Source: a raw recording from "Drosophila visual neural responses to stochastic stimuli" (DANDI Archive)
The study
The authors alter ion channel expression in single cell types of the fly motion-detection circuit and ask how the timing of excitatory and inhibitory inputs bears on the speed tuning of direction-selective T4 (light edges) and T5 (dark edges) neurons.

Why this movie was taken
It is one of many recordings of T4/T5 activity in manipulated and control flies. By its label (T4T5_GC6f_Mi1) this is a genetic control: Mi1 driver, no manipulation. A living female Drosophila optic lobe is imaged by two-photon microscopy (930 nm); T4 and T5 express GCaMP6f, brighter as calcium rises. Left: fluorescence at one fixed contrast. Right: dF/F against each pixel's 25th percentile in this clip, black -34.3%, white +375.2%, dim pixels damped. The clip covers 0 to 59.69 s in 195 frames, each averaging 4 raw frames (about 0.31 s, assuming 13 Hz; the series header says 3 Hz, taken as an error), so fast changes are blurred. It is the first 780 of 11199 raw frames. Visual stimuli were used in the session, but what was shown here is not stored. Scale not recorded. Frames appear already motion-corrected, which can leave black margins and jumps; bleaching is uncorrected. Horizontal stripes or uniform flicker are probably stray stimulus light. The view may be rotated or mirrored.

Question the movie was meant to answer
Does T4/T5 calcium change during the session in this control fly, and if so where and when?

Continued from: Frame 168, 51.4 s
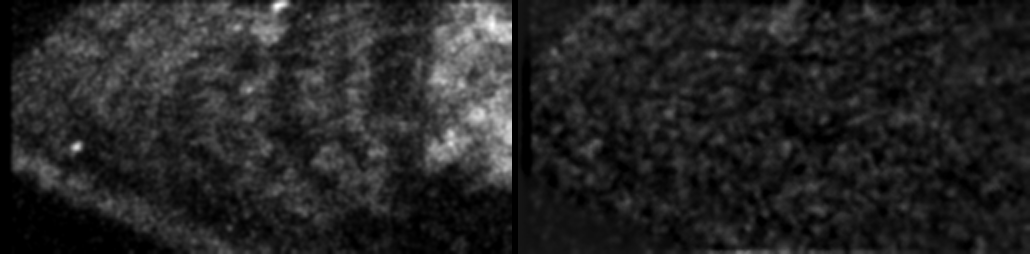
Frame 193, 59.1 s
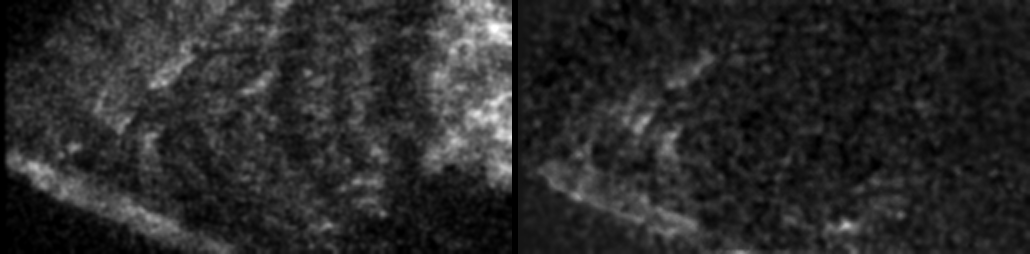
T4/T5 neurons rest for several seconds, then enter a fifth bout, first seen at the neuropil edge. GCaMP6f stays near baseline through 56.6 s. By 57.5 s thin fibres and a small cluster at the edge are raised, and by 57.8 s the cluster and a thin curved fibre just beyond it are bright, with a weak patch in the band nearer the cell bodies. The compact spot and tissue margin hold position, so calcium entry is the best explanation.

Bouts one and two also began near this edge. By 59.1 s the fibre and cluster have faded and the remaining swellings lie slightly closer to the edge, so the terminals alone give no sweep direction yet. Bouts now recur roughly every 9 to 13 s, which suits repeated stimulation.

The input side keeps building through that lull. Streaks toward the margin brighten from 58.2 s, and the marginal band climbs steadily to about 70% above rest at 59.1 s, while the far corner stays dark. The stray light has been rising since about 57 s. This is the light-edge pattern, so T4 dendrites and axons are probably responding again. The compact spot dims, but the cell bodies keep their usual pattern, so a focus shift hardly explains the band.

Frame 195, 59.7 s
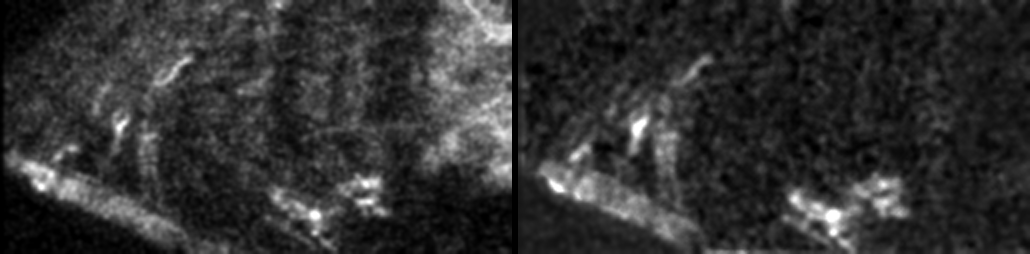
The fifth T4/T5 bout intensifies sharply as the clip ends, recruiting both presumed lobula plate bands at the neuropil edge. The few swellings of 59.1 s become a beaded group by 59.4 s, with a looped cluster beside it nearer the cell bodies. By 59.7 s GCaMP6f fills both and reaches slightly deeper, with one terminal-like swelling near the top of the dF/F scale and raw fluorescence also high. The fading I noted at 59.1 s was therefore a lull, not a decline.

The same two arms, core and streaks were active at 11.7 s, so the first bout's pattern has returned after about 48 s. A repeating stimulus would do this, and an inward sweep would follow, but the clip ends too early to show it. Toward the margin, a short process turns bright at 59.4 s and stays so, and the marginal band reaches about 135% above rest, with the far corner still dark. That again fits T4 dendrites and axons answering a light edge. New fine lines cross the cell bodies and may be cell-body fibres filling with calcium, or a small focus change.

Calcium thus clearly changes in this control fly, in five bouts. Four sweep along the neuropil, and the dendritic band on the margin alternates with the far-corner patch.

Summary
T4 and T5 neurons compare offset excitatory and inhibitory inputs on their dendrites. From other work, preferred-direction motion depolarises them, calcium enters, and their axons carry the signal to four lobula plate layers. Here the population was near rest between five bouts of GCaMP6f activity. The first bout (about 10 to 15 s) and the second (about 23 to 27 s) began at the neuropil edge and stepped through successive terminal-like swellings toward the deep border. The third (about 32 to 37 s) and fourth (about 44.5 to 49 s) began at the deep border and travelled back. Each of these four crossings took roughly two and a half to three seconds. The fifth (from about 57.5 s) was still strengthening when the clip ended and repeated the pattern seen 48 s earlier. The dendritic regions alternated: the band on the tissue margin rose in bouts one, three and five, the far-corner patch in two and four. Light in tissue-free space, probably stray stimulus light, rose during the odd bouts and fell during the even ones. Light and dark edges crossing the eye in turn, driving T4 and then T5, would explain this. The margin would then be medulla layer 10 and the corner the first lobula layer (PMC6338461).

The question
Yes: calcium changes in this control fly, and the movie answers that clearly. It is near baseline at 7.7 s and strongly raised in terminal-like swellings at 12.9 and 59.7 s, in dF/F and in raw fluorescence. Terminal sites and bout times are reliable to about a second, and so is the alternation of the two dendritic regions (about +100 to +175% in one while the other stays below about 25%). Brain displacement was small and brief, near 13 and 24.3 s, and the focal plane differed briefly near 24.0, 33.8 and 50 s, so only some fine fibres are doubtful. Stray light slightly lifts dF/F everywhere while the screen is bright. The split into T4 and T5 is inferred from edge polarity; the movie can't confirm it or name the lobula plate layers. Another control fly shows the same stray-light timing. This clip says nothing about the manipulations or speed tuning.

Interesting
1. Sweep direction reversed after two bouts, and the reversal appeared in both the terminals and the far-corner patch. Many terminal sites were shared by bouts one and three despite opposite travel, so different direction subtypes weren't clearly separated here. I'm confident of the reversal, less of why sites are shared. Recovering stimulus timing, or imaging layers separately during known motion, would test it.

2. A two-lobed terminal-like site stayed raised after the first and third bouts (about 70% above rest at 16.3 s, 96% at 37.2 s) but fell within two seconds after the second and fourth. Both tails came while the screen was probably bright, so sustained T4 drive or slow calcium clearance in T4 terminals could explain them. I'm confident it's the same site. Voltage imaging with calcium imaging would separate these.

3. Small local rises near the original edge (around 18 s and 39.7 to 42.5 s) and at the two-lobed site (21.5 s) all fell in the bright phases, not the dark ones. They might be weak responses to steady light or spontaneous activity. I have low to moderate confidence because the signals are faint. Holding the screen bright or dark, without motion, would distinguish these.

